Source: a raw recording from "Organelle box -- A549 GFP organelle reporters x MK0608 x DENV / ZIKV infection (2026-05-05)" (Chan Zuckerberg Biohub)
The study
Live human A549 lung adenocarcinoma cells carrying one GFP organelle marker (SEC61B, TOMM20 or G3BP1) and one mCherry virus reporter are imaged with or without dengue (DENV) or Zika virus, and with the replication inhibitor MK-0608 or its solvent DMSO.

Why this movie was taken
It is one of 16 fields of the uninfected, DMSO-only well, a no-virus, no-drug control; the companion well B3 is uninfected with 30 µM MK-0608. Fields of one well may overlap and are not independent replicates. Nobody chose this field for what it shows. Top left: GFP-SEC61B, an endoplasmic reticulum marker (maximum projection, possibly not the cells' whole depth). Top right: label-free phase, one plane. Bottom left: mCherry pAL40, a DENV infection sensor; from general knowledge, such sensors sit on the ER and move into the nucleus when cut by viral protease. Bottom right: merge, GFP green, mCherry magenta. Spinning-disk confocal, 0.353 µm per pixel, 4 frames at 0, 6, 12 and 18 h after the first; cells can move, divide or detach unseen between frames. Fluorescence is reduced in size, gamma 0.7, fixed contrast; the brightest parts can saturate. No bleaching, drift or focus correction.

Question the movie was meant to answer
Without virus or antiviral, how do the cells, the ER marker and the sensor look over 18 h, and does anything change?

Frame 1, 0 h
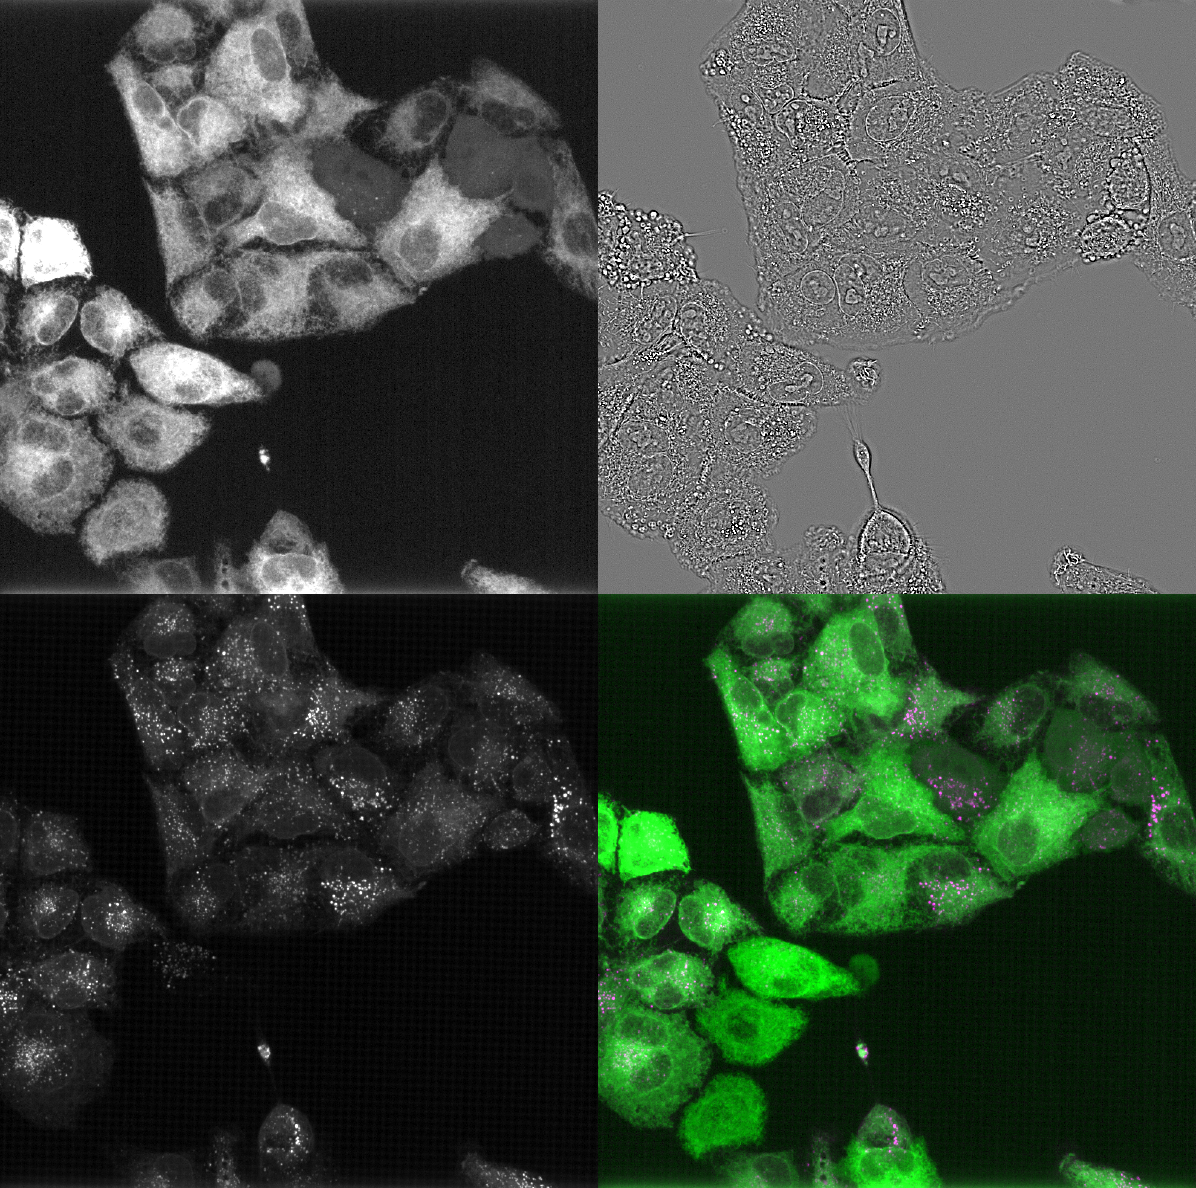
These are A549 cells, a lung adenocarcinoma line that grows as epithelial islands, spreading and crawling into open substrate. SEC61B, a small tail-anchored subunit of the translocon that feeds new proteins into the ER, carries GFP here, so it traces the ER and the continuous nuclear envelope. Flaviviruses replicate on remodelled ER membranes, and their protease would cut the pAL40 sensor, probably releasing mCherry to the nucleus. With no virus and only DMSO, this well asks how much ER and sensor vary on their own.

At the start, two spread islands flank bare substrate. In many cells SEC61B fills the perinuclear cytoplasm, thins into a mesh toward the edge and rims darker nuclei, as expected of intact ER. Its level differs greatly between neighbours: a few cells are very bright, while others have only a faint diffuse signal, so expression is mosaic. The sensor is also uneven, nearly absent from some SEC61B-positive cells. Elsewhere it gives a weak cytoplasmic haze, some nuclear rims and many bright puncta, and nuclei stay at about the level of the haze, consistent with uncut sensor. The puncta are probably lysosomes, where mCherry keeps fluorescing (PMC3931630), though aggregates are possible.

Not every cell is calm. The very bright SEC61B pair at the left margin is packed with refractile bodies in phase, and two faint cells near the right edge are ringed by them, probably surface blebs. Below the islands, a rounded cell is probably in mitosis: it shows no nucleus with nucleoli, and an ER-poor, plate-like void crosses it. It still extends a thin process whose swelling carries both markers.

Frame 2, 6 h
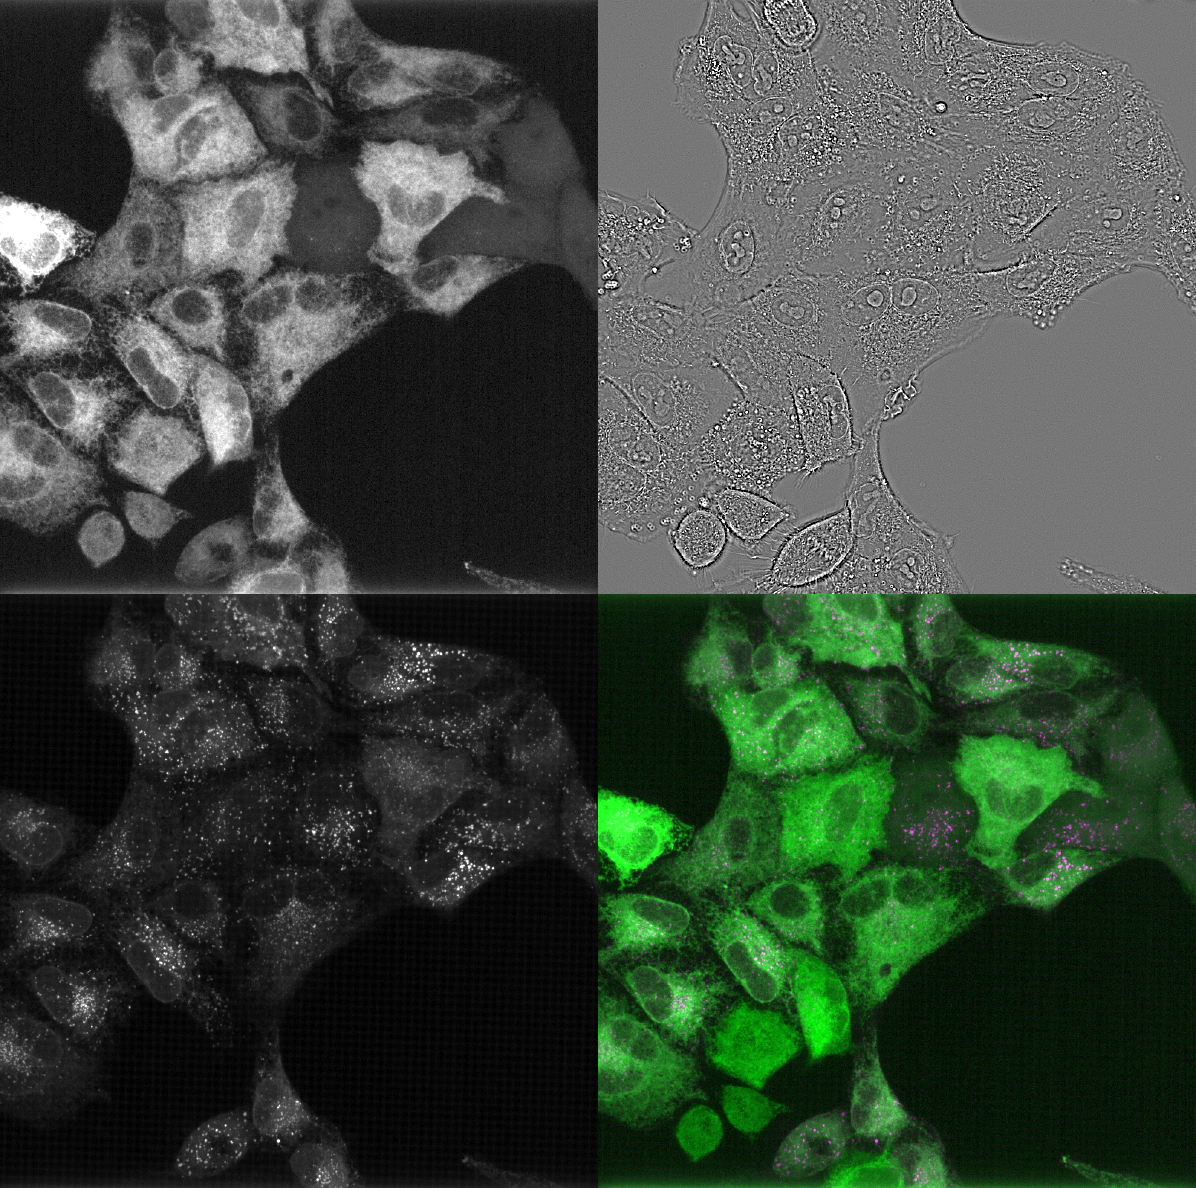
The epithelial islands have crawled and spread into each other, closing the gap between them into one sheet; cover has risen from about 59% to 69% of the field, with open substrate left below. The advancing cells probably pushed out actin-driven lamellipodia and then formed cell-cell contacts. In the cells now filling the gap, SEC61B still makes a reticular mesh around clear nuclear rims, so the ER has stretched with the cells rather than collapsing or fragmenting. One of these spread cells holds two adjoining nuclei, each with a prominent nucleolus and no visible border between them, so it is probably binucleate.

Below, a rounded, spindle-shaped cell on retraction fibres is very probably in mitosis. Its nuclear rim is gone, and both SEC61B and the sensor leave a central void with coarse chromosome-like texture in phase, as when ER membranes are kept out of the spindle zone (PMC9066052). The earlier beaded process is gone; the tapered cell now linking the lower group to the sheet has marker levels like the earlier rounded cell's and may be it or a daughter. At the lower left, two small, compact neighbours with similar SEC61B and no sensor lie near where one larger cell with the same pattern sat, probably daughters of an unseen division.

The very bright cell at the left margin has flattened and lost most of its refractile bodies, so that state can be reversible. Very bright and very faint SEC61B cells still sit side by side. The sensor remains in haze and puncta without nuclear accumulation, so movement, spreading and mitosis have not caused a false infection signal.

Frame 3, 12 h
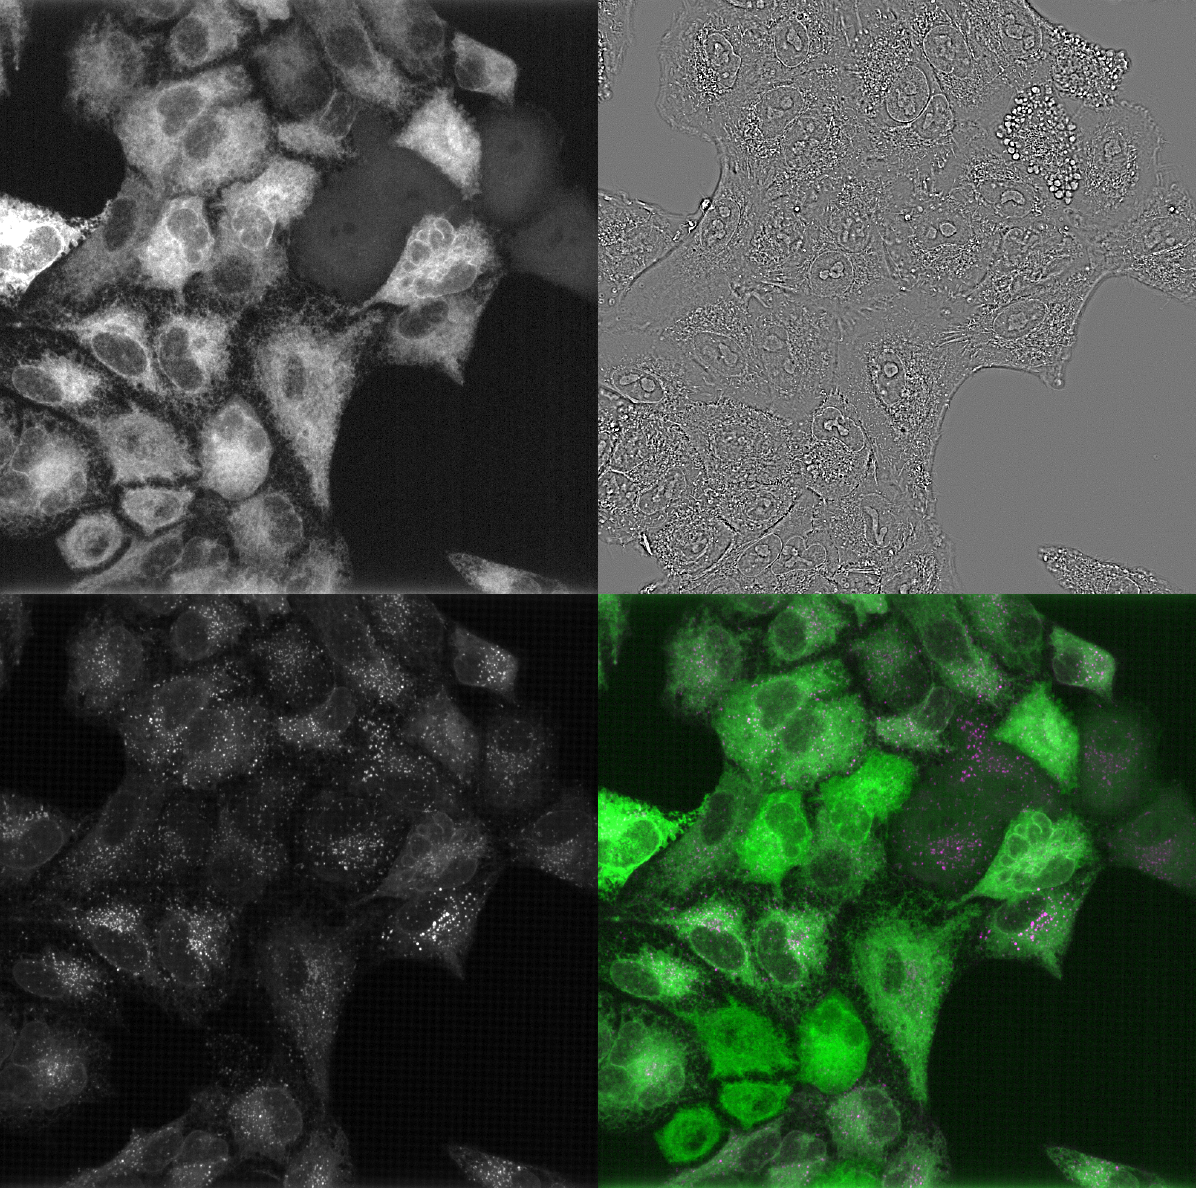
The sheet is still growing and rearranging, now covering about 77% of the field, and some nuclei are misshapen without any virus. In the middle, one bright, sensor-poor SEC61B cell has given way to two smaller neighbours with the same marker pattern, probably daughters of an unseen division; SEC61B folds divide both their nuclei into lobes. The compact pair at the lower left has flattened and shows clearer nuclear rims, as expected of daughters respreading, which strengthens the earlier guess. The cell that was in mitosis below is gone as a rounded cell, and two flat, sensor-positive nuclei lie near its place, possibly its daughters.

Near the right margin, one cell holds a cluster of unequal compartments, rimmed by both SEC61B and the sensor. The ER-continuous envelope has probably enclosed scattered chromosomes as micronuclei after a faulty mitosis, which is common in aneuploid tumour lines; without a DNA marker, a lobed nucleus or vacuoles remain possible. Just above it, a bright cell is packed with round, refractile bodies in phase. They lie along and beyond its SEC61B margin and leave no matching holes in its ER, which points to surface blebs more than vacuoles, as in the cells that carried them at the start. Both cells have the SEC61B and sensor levels of one cell with paired nuclei seen there at 6 h, so they may be its daughters.

Elsewhere the ER keeps its mesh. The sensor stays in haze and puncta without nuclear accumulation, even in these odd cells.

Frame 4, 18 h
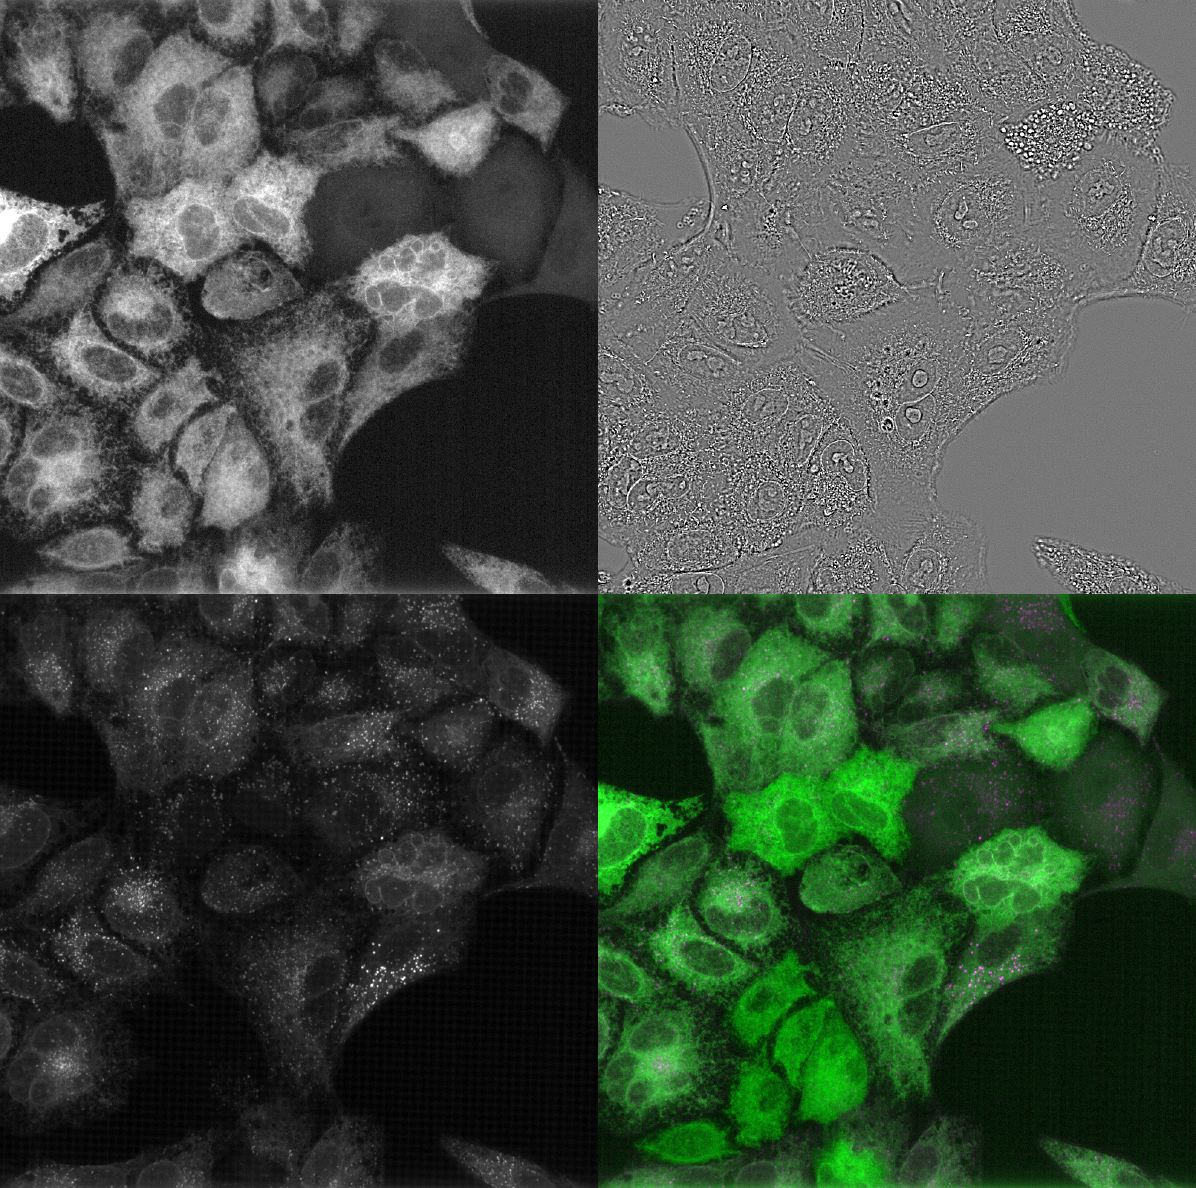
The sheet keeps growing, to about 82% of the field, and the odd cells are mostly persisting rather than dying. The micronucleated cell has spread, and SEC61B still rims its many unequal compartments, so it has survived at least six hours. The central pair behaved differently: both daughters have flattened into reticular ER, and their lobed nuclei have smoothed, keeping at most a fold. That contrast favours true micronuclei in the first cell, since most micronuclei persist in other cells (PMC7502055), but does not exclude stable lobes. Its refractile neighbour is still attached, SEC61B-positive and covered with bodies, which argues against apoptotic blebbing, usually a faster process, and fits long-lived surface blebs.

The lower spread cell shows two nuclei, each with a prominent nucleolus and no visible border between them. A cell with the same two nuclei was already in this area at 6 h, so this is probably that binucleate cell with one nucleus hidden at 12 h, rather than a new failed cytokinesis. Among the sensor-poor cells at lower left, two abutting cells now lie near where one compact cell sat, probably another unseen division.

A contracted oval cell in mid-sheet, on retraction fibres, has lost its nucleoli and shows coarse central texture with ER-rimmed dark holes; it resembles the dividing cell at 6 h and is probably entering or passing through mitosis, though stress is possible. The sensor still shows no nuclear accumulation, so over 18 h division, movement and abnormality have not mimicked infection in this field. Its puncta, however, have dimmed steadily to about half their 0 h signal per cell area, while the haze has held.

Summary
A549 cells adhere, crawl and divide as an epithelial sheet, while SEC61B marks the ER and its continuous nuclear envelope, and the pAL40 sensor waits for viral protease. At 0 h two islands flank bare substrate; by 6 h they have joined, and cover rises from about 59% to 82% of the field by 18 h, with the ER mesh extending into the spread cells. Compact pairs with matching marker levels replace single cells, then flatten, which suggests divisions. Mitosis itself is very probably caught at 6 h, in a rounded cell without a nuclear rim whose ER and sensor leave a chromosome-like void, and probably at 0 and 18 h in similar rounded cells. Cells covered with refractile bodies are present from 0 h; one had flattened and lost most of them by 6 h, while another keeps them from 12 to 18 h. At 12 h one cell contains many SEC61B-rimmed compartments, still there at 18 h. The lower spread cell's two nuclei at 18 h need not mean recent cytokinesis failure, because a cell with two such nuclei was already in that area at 6 h. Throughout, SEC61B remains mosaic, and the sensor stays in cytoplasmic haze, some nuclear rims and puncta.

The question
The movie answers it partly. All four frames show reticular ER and intact nuclear rims in most cells, strong cell-to-cell differences in both markers, and no nuclear accumulation of the sensor; a related ER-anchored sensor moved into nuclei from about 8 h after DENV infection but not in mock cells (PMC9640912). Sampled nuclei carried about 0.4 to 1.3 times the nearby cytoplasmic signal, so weak nuclear haze is normal here, and projection may add to it. What changes is the sheet, which closes, rearranges and gains cells, and the puncta, whose signal per cell area falls steadily to about half while the haze holds. The same fall, by 20 to 41%, occurs in two other DMSO fields and one MK-0608 field, so it is not special to this field. Dilution as cells grow and divide could explain much of it; bleaching of long-lived mCherry or lysosomal turnover may add. Blebs, lobed nuclei and rounded cells occur without virus and should not be scored as infection. Fields at six-hour spacing cannot give rates, exclude brief events, or show that the sensor would respond to infection or that DMSO is harmless.

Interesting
First, the faint SEC61B cells have smooth GFP extending across the nucleus, with small dark nucleoli, in all four frames. This could be free GFP clipped from the marker, or autofluorescence. I am fairly sure of the pattern, not the cause; sort these cells, then use anti-GFP blots, ER co-staining and unlabelled controls.

Second, SEC61B-positive cells with almost no sensor at lower left go from three to four, four and five, suggesting inherited sensor loss or silencing. Such cells might miss infection. Confidence is moderate, since migration could contribute; track at 10-minute intervals, clone them, and measure sensor DNA and RNA, then infect.

Third, a bright cell at 6 h with paired or lobed nuclei gives way at 12 h to the multi-compartment cell and the refractile neighbour, both sharing its marker levels. They could be daughters of a faulty division. In another DMSO field a very bright cell likewise gives way to a refractile pair that stays attached, so this look may follow division or high marker expression rather than death. Confidence is low; image a DNA dye and lamin through mitosis, and add membrane and lipid dyes for the refractile bodies.

